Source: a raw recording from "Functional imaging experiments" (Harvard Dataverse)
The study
Two-photon imaging of 27 tethered flies, each expressing GCaMP6s and tdTomato in one mushroom body output neuron type (MBON03, MBON04 or MBON22). Each fly had five 5-minute trials: alone, before, during, and 1 h and 2 h after a second fly entered. The first trial is that fly's control.

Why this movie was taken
One recording of many, not selected for its content. It is epoch 3 of 5, with a second fly just let into the arena. The head-fixed adult female walks on an air-supported ball; she is inferred from the label "iso" to be single-housed. One plane shows MBON04 (beta'2mp-bilateral) neurites in three panels of the same field. Top, green: GCaMP6s (calcium). Middle: dF/F, black (0 or less) to pale yellow (2.5 or more), relative to each pixel's 20th percentile. Bottom, magenta: tdTomato, a calcium-insensitive structural marker. 300 frames, 1.00 s apart, 0 to 300.6 s, each averaging 8 raw frames; 0.311 µm/pixel; orientation unknown. Images are rigidly aligned and smoothed, with edges filled by reflection. Focal drift, deformation and bleaching are uncorrected, so changes shared with tdTomato may not be calcium. The authors excluded the first minute because scanning onset appeared to affect fluorescence. No timed stimulus; walking and encounters are not shown.

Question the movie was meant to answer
Does calcium in MBON04 neurites vary while a second fly is newly present, and if so when and where?

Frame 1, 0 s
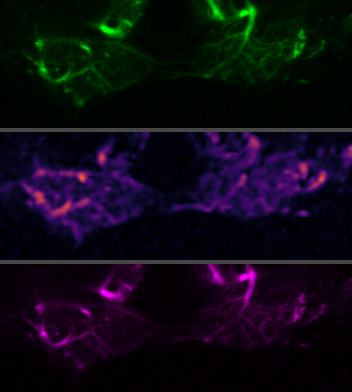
MBON04 is a glutamatergic output neuron of the mushroom body, with one cell per hemisphere. In other work, it extends sparse dendrites into the β′2mp compartment, where Kenyon cells drive them and dopamine neurons can adjust those synapses, and it sends dense axons to both sides of the brain (PMC4273437). Depolarization opens calcium channels, so GCaMP6s reports activity, smoothed over about a second or more, while tdTomato reports only where membrane and cytoplasm lie. The experiment asks whether this output varies now that a second fly, a source of odour, visual motion and touch, shares the arena.

In this plane MBON04 neurites form two branched arbors, one per hemisphere, linked by thin processes crossing the midline; thicker neurites feed the fine meshwork. Because the axons are bilateral, each arbor may contain branches of both cells, and one plane cannot separate dendrite from axon here.

Both arbors and part of the crossing tract already sit modestly above their own low baselines, with the strongest dF/F in patches along the outer branches. That could be moderate ongoing activity shared by both sides. However, scanning has only just begun, and later bleaching or a focal shift would also raise early dF/F. Patchy values beside thick neurites probably include some displacement, so I treat this as a starting state, not a response to the visitor.

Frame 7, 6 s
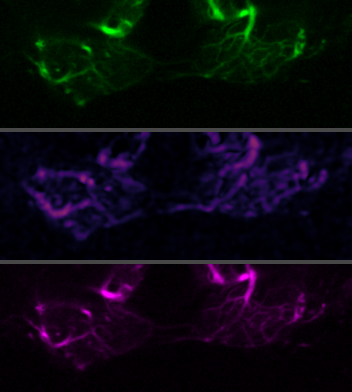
MBON04 calcium settles steadily from its starting level in both hemispheres. GCaMP6s dF/F is highest at about 1 s, most clearly in the outer branches of one arbor, then declines in almost every second to 6 s, by which time the fine meshwork has lost some 40% of its peak dF/F. Relative to tdTomato in the same arbors, GCaMP6s falls by about 10 to 15%, so bleaching or loss of focus common to both markers explains only part of it.

A shared drop in Kenyon cell drive or in the neurons' excitability could lower both arbors together, with calcium clearance and slow GCaMP6s unbinding setting the pace. The scanning-onset effect is an equally good candidate: in this fly's preceding trial, with the other fly out of sight, GCaMP6s relative to tdTomato also starts high and falls over the first seconds. tdTomato shows that some fine branches shift slightly by 6 s, and thick neurites hold their dF/F beside the dimming mesh, probably partly through displacement. Nothing here can be tied to the visitor.

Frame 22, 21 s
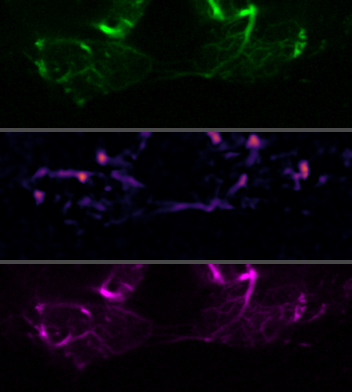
MBON04 calcium keeps falling in both hemispheres, mostly after about 11 s, until the fine meshwork lies near its own baseline by 18 to 21 s. GCaMP6s dims in the mesh and in the thick lower branch of one arbor, whereas tdTomato still shows these branches with much less loss, so fading common to both markers cannot explain the whole decline. A fall over some ten seconds is slower than GCaMP6s decay after a single burst. It more likely reflects a gradual loss of tonic drive or excitability, or the scanning-onset effect, which remains a strong rival.

The compact hot spots and crossing tract do not show a local calcium response. They are strong at 11, 14, 16 and 21 s but weak at 8 and 18 s, recurring at the same sites in both hemispheres, and tdTomato also brightens in the tract at 21 s. The tissue is probably shifting slightly through the focal plane, perhaps as the fly moves. No response to the visitor can be identified.

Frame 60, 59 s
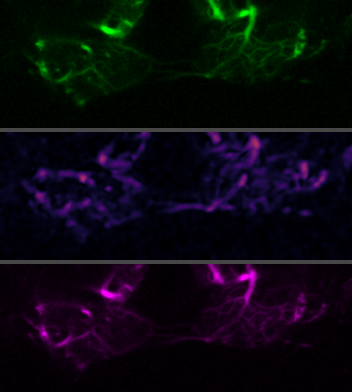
MBON04 calcium recovers in brief rises rather than one climb, and both hemispheres take part. The first starts at once: between 21 and 24 s dF/F spreads through the fine meshwork of both arbors, and GCaMP6s gains about 12% relative to tdTomato, before fading again by 27 s. The arbors then fluctuate near baseline, with a small rise at about 48 s and a drop at 54 s, clearer in one arbor, and the meshwork brightens again by 59 s to about the 24 s level.

The tissue shifts around 23 to 24 s, so the hot spots and crossing tract partly report displacement then, but the gain relative to tdTomato covers both whole arbors. Rises lasting a few seconds suit short bouts of Kenyon cell drive, or of spiking that reaches both sides through the bilateral axons, smoothed by slow GCaMP6s decay.

Their return also argues against bleaching or a one-way scanning-onset decay as the whole explanation for the earlier fall, though all this lies within the minute the authors excluded. The hot spots strengthen at 35 and 53 s along with tdTomato, consistent with tissue movement. A link to the visitor remains untested.

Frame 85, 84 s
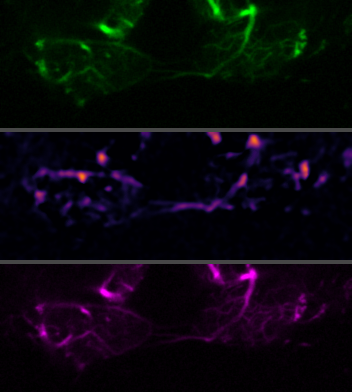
MBON04 calcium rises and falls in a run of brief events lasting a few seconds, together in both hemispheres. The arbors are low at 61 to 62 s, brighten diffusely at 64 to 66 s, rise again to a peak at about 73 s, dip at 76 s and peak once more at 78 s before falling to a low level by 81 to 84 s. Relative to tdTomato, GCaMP6s swings by some 10 to 15% across these events, and tdTomato shows no matching general gain in the meshwork, so calcium is the likely cause. Brief bouts of Kenyon cell drive, or spikes reaching both sides through bilateral axons, could produce it.

The upper edge of one arbor, the crossing tract and the neurite feeding it behave differently. They peak at about 67 and 82 s, when the mesh is middling or low, and tdTomato strengthens there by the same amount at the same moments, so these peaks report movement through the plane. The edge and tract also sit brighter in both markers from about 66 s than before, a lasting small shift in the slice sampled.

The excluded minute is over, making scanning onset less likely, but nothing ties these changes to the visitor.

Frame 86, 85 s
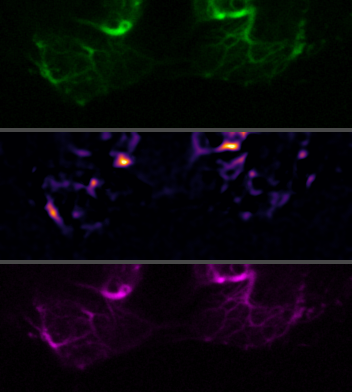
MBON04's neurites move relative to the imaging plane within this second, so a different slice of the arbors is sampled and no calcium event can be read from the change. The crossing tract and the neurite feeding it almost vanish from GCaMP6s and tdTomato alike, while thick neurites above both arbors take on looped or linked profiles and a branching network appears beneath one of them, again in both markers. Calcium cannot make tdTomato-labelled branches appear or disappear, and GCaMP6s would not normally clear so completely in one second.

The new dF/F peaks lie on these newly sampled thick neurites, so they probably reflect bright neurite replacing dimmer tissue rather than local influx. This strengthens the movement explanation for the tract and edge signals at 84 s. A brain shift from the fly's own movement is a plausible cause, but behaviour is not shown. Any real calcium change here, or reaction to the visitor, cannot be separated from the displacement.

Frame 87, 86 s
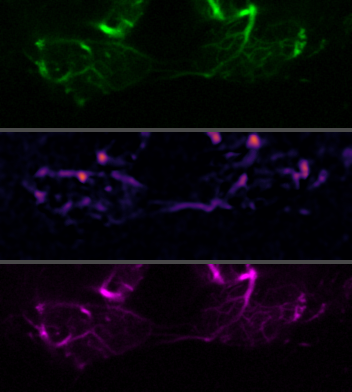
MBON04's arbors swing back toward the plane sampled at 84 s, so the displacement at 85 s was brief and at least partly reversible. The crossing tract, the neurite feeding it and the upper edge of one arbor return within a second in both GCaMP6s and tdTomato, while the looped profiles of the thick neurites above both arbors open into separate segments. Because tdTomato regains the same branches, the dF/F along the tract mainly reports neurite re-entering the plane, not calcium spreading across the midline.

A quick out-and-back shift suits a transient push on the brain, perhaps from muscle contraction during a leg, proboscis or body movement, better than slow focal drift; behaviour is not shown. The intense dF/F peaks on the thick neurites weaken as their profiles change, supporting the earlier movement reading. The fine meshwork shows no broad rise shared by both arbors, so I see no evidence of a calcium burst accompanying the shift, though a small one could be hidden.

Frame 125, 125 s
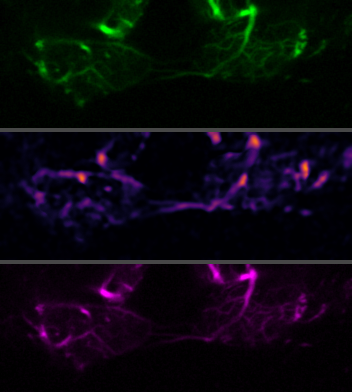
MBON04 calcium keeps rising and falling in brief events shared by both arbors. GCaMP6s stays low until about 91 s, then gains some 13% relative to tdTomato by 92 to 93 s, and smaller rises follow at about 98, 101 and 112 s. The arbors dip at about 118 s, then brighten more slowly to 125 s, when the meshwork of one arbor is especially clear. tdTomato in the meshwork shows no matching gain, so these rises probably report calcium. Each lasts only a few seconds, as expected for short bouts of activity filtered by GCaMP6s.

The upper edge, the crossing tract and the thick-neurite sites are a poorer guide. The edge is brightest at 93, 98, 107 and 112 s, and tdTomato strengthens there almost equally each time, so most of their dF/F is displacement. At about 107 s the edge and tract flare while the meshwork barely changes. Any calcium in the tract is a small addition to this.

Spiking carried by bilateral axons, or Kenyon cell drive shared by both sides, could raise both arbors together; no starting site or direction of spread is resolved. Without behaviour, the visitor's role remains unknown.

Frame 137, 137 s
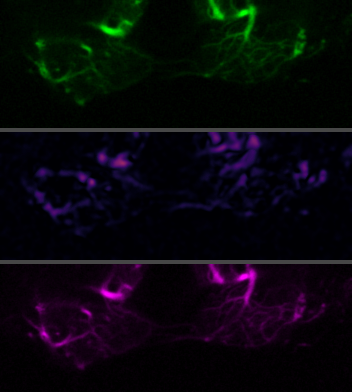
MBON04 calcium ebbs over about ten seconds while its neurites rock through the plane. Relative to tdTomato, GCaMP6s in both arbors declines gradually from about 126 s to roughly 8 to 10% lower by 137 s. That slow fall, shared by both sides, suits easing Kenyon cell drive or excitability, with GCaMP6s decay smoothing it.

The crossing tract and the upper edge of one arbor tell a different story. Their dF/F peaks at 129 s, falls through 133 s, rebounds at 135 s and drops sharply at 137 s, and tdTomato does the same each time. By 137 s the edge, tract and feeding neurite have faded in both markers, while branches beneath the thick neurite of the opposite arbor become clearer. The arbors remain labelled, but a different slice of them is sampled, so the sharp final drop is not a sudden loss of calcium.

Small brain movements, perhaps caused by the fly's own muscles, probably explain these swings. A response to the visitor cannot be identified.

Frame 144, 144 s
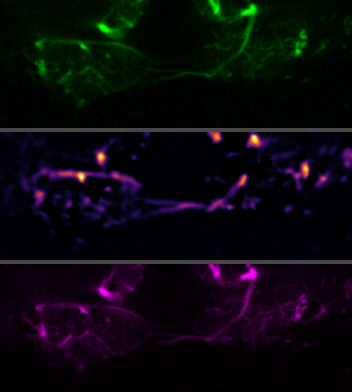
MBON04's arbors drift back over about seven seconds toward the plane sampled before 137 s, so the climbing dF/F mainly reports neurites re-entering focus, not a wave of calcium crossing the midline. The crossing tract, its feeding neurite and the upper edge of one arbor regain GCaMP6s and tdTomato together. Meanwhile, the thick lower branch of that arbor and the fine branches beneath the opposite thick neurite fade in both markers. Gains and losses that match in a calcium-insensitive marker are the signature of a changed slice.

The return is uneven: the tract partly recovers by 138 s, changes little until a small dip at 142 s, then strengthens through 144 s. This is slower than the one-second swing at 85 to 86 s, and probably reflects the brain relaxing or a gradual change in posture. The fine meshwork shows no shared rise, so I see no clear calcium burst, though a modest increase within the tract could be hidden. Nothing here identifies a response to the visitor.

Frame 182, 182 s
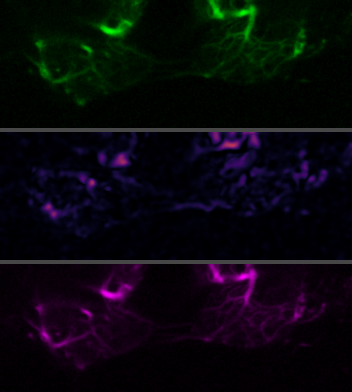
MBON04 calcium rises twice in both hemispheres while the neurites keep rocking through the plane. Between 149 and 155 s the fine meshwork brightens and GCaMP6s gains about 10% relative to tdTomato, then falls to a low at 163 s. Within the next two seconds it jumps by about 20%, spreading diffusely over both arbors by 165 s, and mostly fades a second later, leaving a moderate level that eases towards 181 s. tdTomato changes little in the meshwork at 165 s, and the edge and tract gain far less than the mesh, so this is probably a brief shared burst. Kenyon cell drive to both cells, or spikes carried by bilateral axons, could cause it.

The crossing tract and the upper edge of one arbor mostly follow movement. Their dF/F is weak at 150 s, stronger at 157 s, dim at 163 s, strong at 170 and 178 s and faint at 182 s, and tdTomato strengthens and weakens with them. At 182 s the thick neurites above the opposite arbor join and the fine branches beneath them sharpen, a partial move toward the slice seen at 85 s. Repeated returns favour reversible brain motion, probably driven by the fly's muscles, over one-way focal drift. Nothing links either signal to the visitor.

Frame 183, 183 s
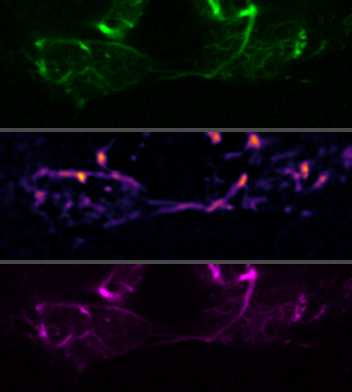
MBON04's arbors snap back within one second toward the plane sampled at 176 s, so the sudden dF/F along the midline tract is mainly neurite re-entering the slice, not a calcium wave crossing between hemispheres. The tract, its feeding neurite and the upper edge of one arbor regain GCaMP6s and tdTomato together. At the same time, the thick lower branch of that arbor and the fine branches beneath the opposite thick neurite weaken in both markers, and the joined thick profiles separate. GCaMP6s can rise this fast, but calcium would not exchange one set of tdTomato-labelled branches for another.

The return is as quick as at 86 s, unlike the slow recovery to 144 s, and suits release of a brief muscle-driven push on the brain, though behaviour is not shown. Sites that neurites often leave also have low baselines, which inflates their dF/F on return. The fine meshwork shows no broad shared rise, so neither a burst nor a response to the visitor is evident.

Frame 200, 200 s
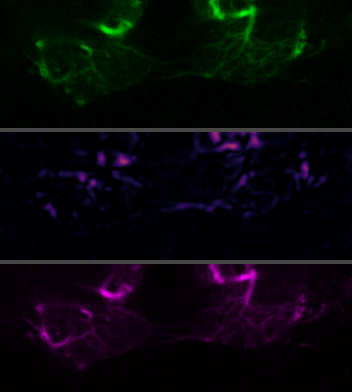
MBON04 calcium ebbs in both hemispheres before the tissue makes its next large shift. GCaMP6s relative to tdTomato holds steady from 183 to 188 s, then declines from about 189 s to a level some 9 to 14% lower by 195 s, where it stays to 199 s. The fine meshwork of both arbors dims with it, and by 197 s lies close to its own baseline. A decline over several seconds, shared by both sides, suits easing Kenyon cell drive or lower excitability.

The edge and tract rock meanwhile. Their dF/F is low at 191 s, rebounds at 194 s and slips again by 197 s, but tdTomato at the edge and tract rises and falls in step, and the meshwork does not join the rebound. That swing is therefore displacement.

By 200 s the edge and tract weaken in both markers while thick profiles join and fine branches beneath one sharpen, as at 182 s. The tract survives faintly, suggesting a partial displacement, probably muscle-driven. The final dF/F drop combines this shift with calcium that was already low. No response to the visitor can be identified.

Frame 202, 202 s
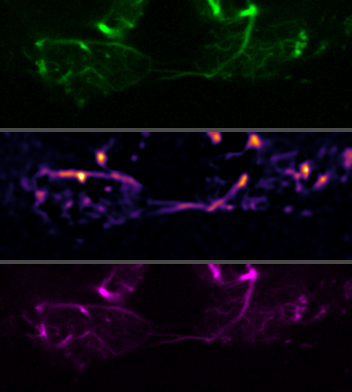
MBON04 calcium rises within one second in both hemispheres, before the tissue moves most. At 201 s, GCaMP6s dF/F increases diffusely in the fine meshwork of both arbors, along the lower branch of one arbor and in the tract. tdTomato still shows nearly the arrangement seen at 200 s, and relative to it GCaMP6s gains about 12% in each arbor. The gain is kept at 202 s despite a further change of slice, which makes displacement an unlikely cause. A shared increase in Kenyon cell drive or in MBON04's excitability, or spikes reaching both sides, could do this.

By 202 s the arbors have swung back to, or slightly past, the slice last held at 197 s. The upper edge, tract and feeding neurite strengthen in both markers, the joined thick profiles separate, and the lower branch breaks up, so the strongest dF/F there mostly reports neurite re-entry. The rise and movement could share a cause, such as a bout of activity by the fly, but neither that nor the visitor's role can be tested here.

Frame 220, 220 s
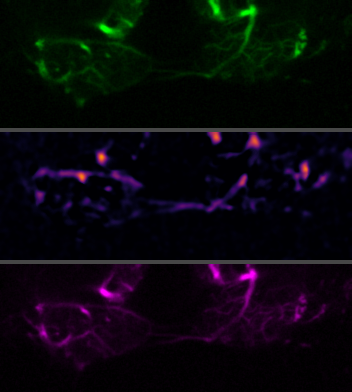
MBON04 calcium stays raised for a few seconds, then ebbs and rises again in both hemispheres while the neurites rock between neighbouring depths. GCaMP6s relative to tdTomato peaks at about 204 s and eases over some five seconds to a low at 209 to 210 s. It rises again at 211 to 212 s, more in one arbor, falls by 215 to 216 s, recovers slightly at 218 s and is middling at 220 s. Waves of this length fit short bouts of Kenyon cell drive, or of spiking that reaches both sides, filtered by GCaMP6s.

The upper edge of one arbor, the tract and the thick neurites vary faster. They are strong in dF/F at 202, 208 to 209 and 214 s but weaker at 205 and 211 s, and tdTomato strengthens and weakens along the edge with them. The edge is brightest at 209 s, just as the arbors' calcium is low. These swings are displacement, smaller than at 182 s since the tract never disappears, and could come from small repeated muscle movements.

The dimmer edge at 220 s is likewise mostly a shifted slice. No response to the visitor can be identified.

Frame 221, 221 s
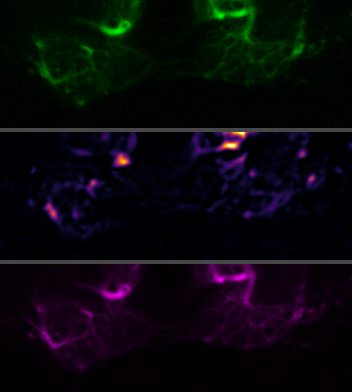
MBON04's arbors jump within one second to the alternate depth seen at 85 s, and approached at 137 and 182 s, so this frame gives no clean reading of calcium. The crossing tract, its feeding neurite and the upper edge of one arbor fade strongly from GCaMP6s and tdTomato together. The thick neurites above both arbors take on curved, joined or looped profiles, and a fan of fine branches sharpens beneath one of them, also in both markers. The strongest dF/F lies on these newly sampled thick neurites and is probably displacement rather than local calcium influx.

Repeated visits to much the same slice suggest that the brain is pushed along a consistent path and springs back. In other fly preparations, the proboscis is fixed to limit head motion from muscle contraction (PMC8846588), and walking shifts the nerve cord vertically (PMC6197219); here the source is a guess. No response to the visitor can be identified.

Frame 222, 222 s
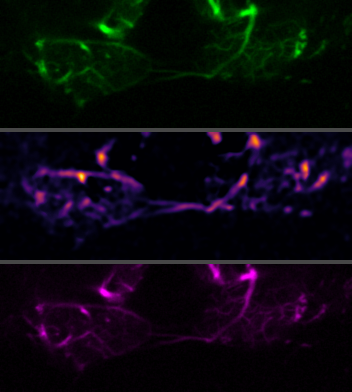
MBON04 calcium is clearly higher in both hemispheres once the arbors spring back to the slice from which they were displaced at 221 s. That slice was also sampled at 220 s, so the two frames can be compared: GCaMP6s has gained about 12 to 14% relative to tdTomato in each arbor, and the fine meshwork of both is brighter, while tdTomato has changed little. A rise within two seconds suits a bout of Kenyon cell drive, or spikes carried to both sides by bilateral axons. Because it begins around the displacement, a bout of activity by the fly could have caused both, but behaviour is not shown.

Much of the change since 221 s is still re-entry. The tract, its feeding neurite and the upper edge of one arbor regain GCaMP6s and tdTomato together, so the strong dF/F along the midline is mainly neurite returning to the plane, not activity crossing between hemispheres. The joined thick profiles separate, the lower branch breaks into segments and the fan of fine branches beneath the opposite thick neurite loses definition, also in both markers. A fast push and release, as at 85 to 86 s, fits a brief muscle contraction. Nothing identifies a response to the visitor.

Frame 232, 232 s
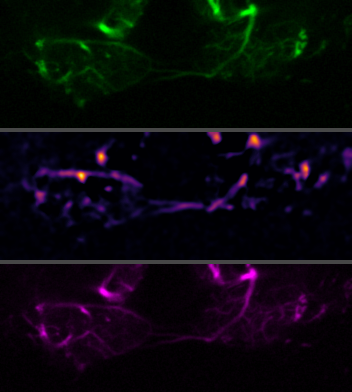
MBON04 calcium holds at a raised plateau in both arbors until about 227 s, then ebbs by 232 s. From 222 to 227 s GCaMP6s in the fine meshwork, upper edge and thick neurites stays bright while tdTomato keeps much the same branches; relative to tdTomato it is the highest sustained level since the opening seconds. A plateau of some five seconds outlasts a single brief burst, so Kenyon cell drive or raised excitability probably continued on both sides.

At 229 s the tissue shifts partway: the edge fades, the lower branch becomes more continuous and the thick profiles change, so the sharp dip there is largely displacement. By 230 s the edge and tract have returned, yet the meshwork and outer branches of both arbors remain dimmer through 232 s. Because tdTomato at 232 s closely matches 222 s, while GCaMP6s relative to it has dropped by about 10%, eased Kenyon cell drive or lower excitability is a reasonable explanation. Nothing ties this to the visitor.

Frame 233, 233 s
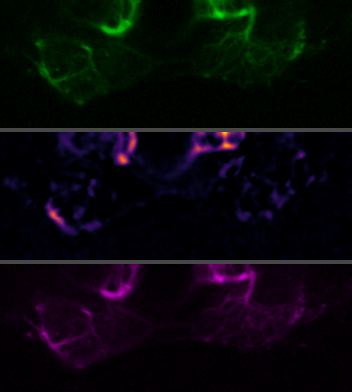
MBON04's arbors are displaced again within one second, to a slice much like those at 85 and 221 s, so the apparent silencing of the midline tract is not a fall in calcium. The upper edge of one arbor, the tract and its feeding neurite fade almost completely from GCaMP6s and tdTomato together. In both markers, the thick neurites above the arbors join into curved profiles, the outer lower branch of one arbor becomes continuous, and the fan beneath the opposite thick neurite sharpens.

The strongest dF/F lies on these newly sampled neurites, where a low baseline exaggerates re-entry. A faint dF/F arc from one thick neurite toward the midline is probably an out-of-focus process at this depth, not spreading activity.

The abrupt jump again suits a muscle-driven push on the brain, though its source is a guess. Whether the ebb seen at 232 s continues cannot be judged, and no response to the visitor is identifiable.

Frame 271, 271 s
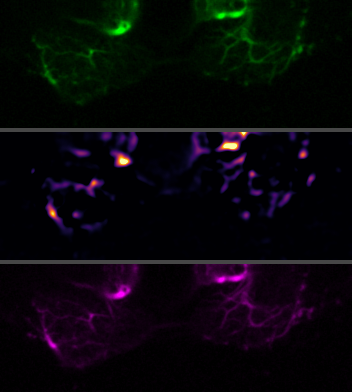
MBON04 calcium first fluctuates, then settles to a low level in both hemispheres while the arbors stay displaced. Relative to tdTomato, GCaMP6s rises at about 234, 242 to 248 and 251 to 252 s, then falls over roughly ten seconds and stays low from 261 to 271 s, some 10 to 15% below the 252 s peak. The sampled slice is much the same before and after this fall, so it probably reflects eased Kenyon cell drive or lower excitability on both sides. It lasts longer than the earlier dips.

The arbors do not spring back this time. Through 271 s they lie near or beyond the 233 s position, with the midline tract and upper edge still faint in GCaMP6s and tdTomato, rocking briefly deeper at times. At 271 s, a loop on one thick neurite and coarse forked branches beneath the opposite one are sharp in both markers, and the dF/F peaks on the thick neurites are mainly that displacement. A sustained change in posture or slow tissue creep fits this phase better than a brief muscle push. No response to the visitor can be identified.

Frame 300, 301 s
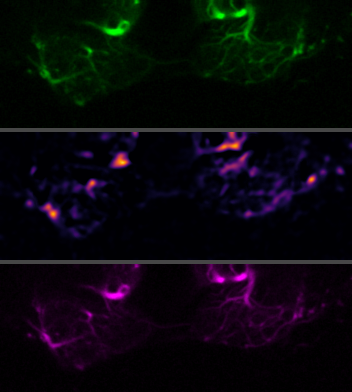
MBON04 calcium stays low until about 288 s, then rises twice, abruptly and in both hemispheres. GCaMP6s relative to tdTomato climbs by about 15 to 20% between 288 and 290 s, brightening the outer and lower branches, and is back to a low level by 295 s. It then rises by about 25% within the last two seconds, when dF/F spreads across the fine meshwork of both arbors, the largest gain since the opening seconds. tdTomato shows no matching general gain, so both rises are probably calcium, perhaps from Kenyon cell drive or from spikes reaching both sides. The thick neurites gain only a few per cent at the end, which could mean stronger calcium entry in fine branches, or that bright, thick processes hide it.

The 271 s depth was a brief excursion, and the arbors return from it within a few seconds. They revisit it near 280 and 288 s, when coarse forks and bright thick neurites reappear in both markers; the first rise follows the return from the last visit. The tract stays faint throughout, so the sustained shift does not reverse. The recording ends before the final rise's duration is known, and without behaviour it cannot be tied to the visitor.

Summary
MBON04 collects Kenyon cell input that dopamine can modify and sends axons to both hemispheres, according to other work. GCaMP6s here follows its calcium, while tdTomato shows which neurites lie in the plane.

Calcium was probably raised in both arbors at 0 s and ebbed to near baseline by 18–21 s, a fall that scanning onset could explain. It then fluctuated in events of a few seconds, seen together in both arbors. Brief rises came near 24, 65, 73, 78, 92, 112, 125, 155, 165 and 201–204 s, a plateau at 222–227 s, and further rises near 252, 290 and 301 s. Longer low phases ran from about 191 to 200 s and from 261 to 288 s.

Tissue movement dominated the edge, tract and thick neurites. At 85, 221 and 233 s, and partly at 137, 182 and 200 s, branches were exchanged in both markers; the 85 and 221 s shifts reversed within a second. After 233 s the arbors stayed displaced, with brief excursions near 271, 280 and 288 s.

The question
The movie answers this partly. MBON04 calcium varies while the second fly is present, over seconds to tens of seconds, in the meshwork of both arbors. After the excluded first minute, GCaMP6s relative to tdTomato mostly stays within about 8% of its median, and the two arbors rise and fall together (correlation about 0.86). The best evidence is the jumps at 165, 201, 222 and 301 s and the ebbs after 188 and 252 s, because tdTomato does not match them. Sharp changes in the tract and edge, including those at 85–86, 182–183, 221–222 and 233 s, mainly report displacement. No starting site or spread is resolved.

None of this can be attributed to the visitor. In the same fly alone, and with the other fly out of sight, fluctuations measured the same way were about as large and as well shared between arbors. This is one fly, and behaviour and encounter times are not shown.

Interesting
1. Calcium rises and falls together in both arbors, in this trial and in the trials without a visitor. Kenyon cell drive shared by both cells, neuromodulation, or spikes in bilateral axons could explain this. Confidence is high for the coupling, low for its cause. Fast volumetric imaging with tdTomato correction, then silencing Kenyon cells or one MBON04, would separate these.

2. The neurites repeatedly visit much the same alternate depth and often spring back within a second, and a similar slice appears briefly when the fly is alone. This suggests a stereotyped mechanical push, perhaps from muscle contraction, and a later sustained posture or creep. Some calcium rises, as at 201, 222 and 290 s, come with or just after a shift, so a bout of activity by the fly may drive both; that link is weak, and residual displacement could mimic it. Confidence is high for movement, low for its source. Synchronised video of legs, proboscis and abdomen, with volumetric tdTomato tracking, would test it.

3. At 301 s the fine meshwork gains about 25% relative to tdTomato while the thick neurites gain only a few per cent. Fine branches may gain more calcium per volume, or local input may stay compartmentalised. Confidence is low because a slight depth offset could contribute. Volumetric imaging with a voltage sensor, and synaptic blockade, would test this.

